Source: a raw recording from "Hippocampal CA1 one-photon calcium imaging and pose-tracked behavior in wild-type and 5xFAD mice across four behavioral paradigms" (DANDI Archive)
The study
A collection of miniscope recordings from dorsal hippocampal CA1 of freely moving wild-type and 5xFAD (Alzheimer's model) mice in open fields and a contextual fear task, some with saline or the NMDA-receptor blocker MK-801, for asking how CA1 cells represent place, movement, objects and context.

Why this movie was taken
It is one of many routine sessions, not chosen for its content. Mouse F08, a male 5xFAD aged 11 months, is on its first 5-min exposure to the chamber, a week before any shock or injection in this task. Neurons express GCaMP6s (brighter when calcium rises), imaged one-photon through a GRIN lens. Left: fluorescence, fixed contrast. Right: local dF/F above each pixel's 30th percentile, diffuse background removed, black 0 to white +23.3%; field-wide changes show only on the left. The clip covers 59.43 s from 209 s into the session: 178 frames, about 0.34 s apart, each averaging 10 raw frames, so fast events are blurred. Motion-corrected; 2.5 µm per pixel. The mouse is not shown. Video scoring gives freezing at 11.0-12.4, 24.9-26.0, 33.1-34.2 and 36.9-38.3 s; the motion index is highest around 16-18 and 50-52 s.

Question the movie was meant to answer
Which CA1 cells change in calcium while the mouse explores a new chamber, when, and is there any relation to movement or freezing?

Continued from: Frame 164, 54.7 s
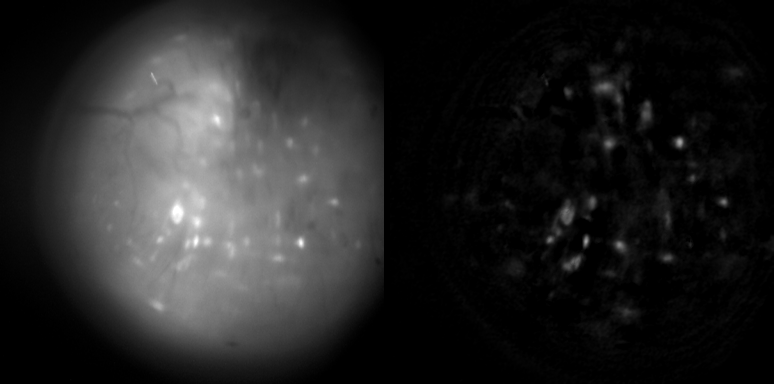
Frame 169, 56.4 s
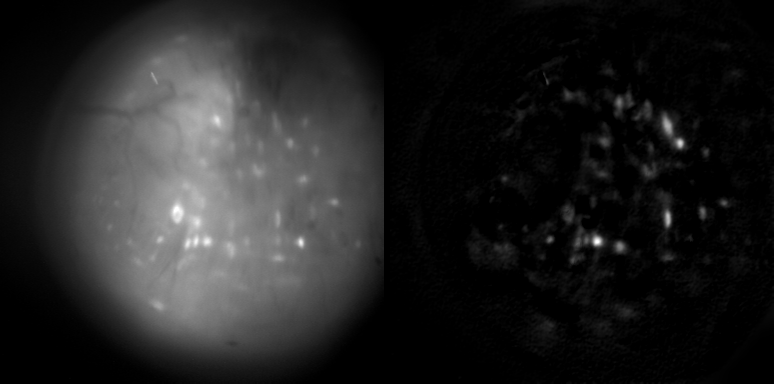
Three CA1 cells or groups burst in turn, with no freezing scored and the motion index still raised over 54–56 s, though well below its 50–52 s peak. High in the field, a cell fires abruptly by 55.1 s, stays bright to 55.7 s and fades through 56.4 s; its compact soma makes firing more convincing than for the vague source there earlier. The spindle-shaped cell rises alongside it and peaks at 55.4 s. A thin process above its soma and streaks below brighten too, then fade while the soma stays bright, as expected if thin processes clear calcium faster.

Activity then moves along the row of three. The middle cell is already active, the left one joins at 55.7 s, and the right one appears at 56.1 s and dominates by 56.4 s, in raw fluorescence too, as the others dim. Such a succession could reflect place input as the mouse moves, but position is unknown.

An elongated cell beside the steady compact upper-right cell also climbs from 55.7 s, while the ring-shaped cell drains slowly. The faint square-edged lower-left patch is probably a motion-correction effect, not firing.

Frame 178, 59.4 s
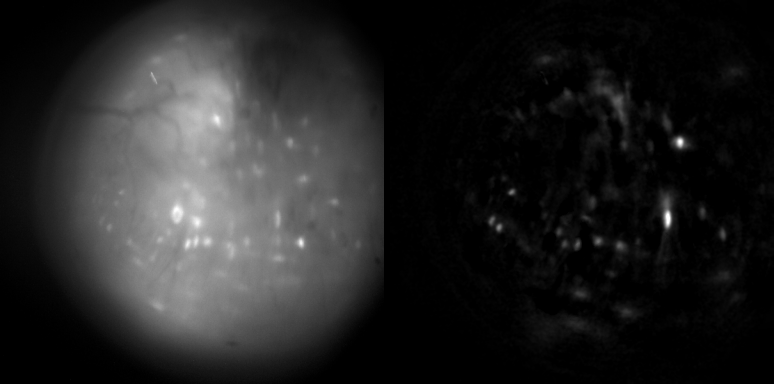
The spindle-shaped cell ends the clip with another burst, about 4 s after its last. Its calcium wanes to a diffuse remnant by 58.4 s, returns by 59.1 s and is strong by 59.4 s. The streaks converging on its lower end and the process above light up with the soma, further support that they belong to it.

The row of three hands activity back: the right cell, strongest to 57.1 s, dims steadily as calcium is cleared. The leftmost cell peaks at about 58.1 s and then fades, while the middle one falls silent by 57.8 s. The elongated upper-right cell also winds down beside its still-active compact neighbour. Left-margin cells appear again, but they sharpen in raw fluorescence too, and a diffuse arch high in the field fits focus or blood volume better than firing.

No freezing or strong movement peak is scored here. Across the clip, small subsets fire repeatedly in shifting combinations, with no shared freezing or movement rule. The spindle-shaped cell comes closest to one: it was silent or weak in all four freezes, but its bursts elsewhere do not track movement. Place or context input is plausible but untestable without position and more sessions.

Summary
CA1 cells act here as a sparse population: small subsets fire while most show little calcium change. Firing opens calcium channels, and GCaMP6s turns each burst into a fast rise and a decay of a second or more.

The oval cell switched on at 7.7 s and surged around 11.4, 18.1 and 24.8 s, its lower streaks lighting with it, then fell silent by 36.6 s. The right-edge cell rose over about 2 s, stayed saturated from about 17.5 to 45 s, then weakened slowly. The spindle-shaped cell burst repeatedly throughout, from 2 s to 59.4 s. The row of three passed activity back and forth, sometimes firing together, and the slender cell below it peaked near 46 s. Up and left of the row, two overlapping sources took turns: a small soma with a tail, strongest in the first 8 s and again at 23–28 s, and a larger ring-shaped body, active at 31–36, 43.3, 46–48 and 53.7 s. Broad patches and vessel outlines may reflect focus or blood volume.

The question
The movie answers this partly. It clearly shows which cells change and when: the oval cell (18.1 and 29.9 s frames), the right-edge cell (18.1–44.0 s), the slender cell (44.0 s) and the spindle (59.4 s).

It shows no population-wide relation to behaviour: the number of active cells stays similar through three periods of raised movement (about 16–24, 40–44 and 50–56 s). The oval cell surged near the 11.0 and 24.9 s freezes, but not those at 33.1 and 36.9 s. The right-edge cell switched on in the first movement period, ignored the second and was fading into the third. The best single-cell candidate is the spindle, which was silent or weak in all four freezes although it was clearly active in about a third of the clip. By chance alone about 1% of time shifts would do as well, but it is one of some 45 cells examined, so this is a lead, not a result. Raw brightness of the whole field rises modestly with movement (rank correlation 0.47 across 2 s bins), which neuropil calcium, focus or blood volume could cause. Without position, place coding cannot be tested.

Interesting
1. The right-edge cell stayed saturated for about 28 s, with an almost flat raw signal. Sustained firing, near the indicator's ceiling, is one reading, and hyperactivity is reported in 5xFAD CA1 pyramidal cells even before local plaques (PMC8204558). But a wild-type mouse in the same task also has cells elevated for over 25 s, one of them a visible sawtooth of repeated bursts, so length alone is no sign of disease. Because the CAG promoter is ubiquitous (PMC8426581), an astrocyte is possible too; cortical astrocytes show whole-cell rises of more than 10 s with locomotion (PMC5524333). Prolonged elevation is certain; its cause is not. Cell-type labelling, plaque staining and position tracking would help.

2. Streaks light up with the oval and spindle somata and usually fade first. They are probably dendrites clearing calcium faster. Earlier I favoured interneurons, but both sets run broadly downward, which also fits pyramidal dendrites in tilted tissue. Confidence is moderate: the streaks are faint, dark vessel-like lines run the same way below the row, and one streak brightened as its soma faded. Two-photon imaging and histology could trace them.

3. The oval cell is nearly invisible in raw fluorescence when silent (0 and 44.0 s), whereas the ring-shaped cell stays bright. Cells may differ in indicator level or resting calcium, the latter possibly altered in 5xFAD. The difference is clear, its cause uncertain. Lifetime calcium imaging and expression staining across genotypes could separate these.

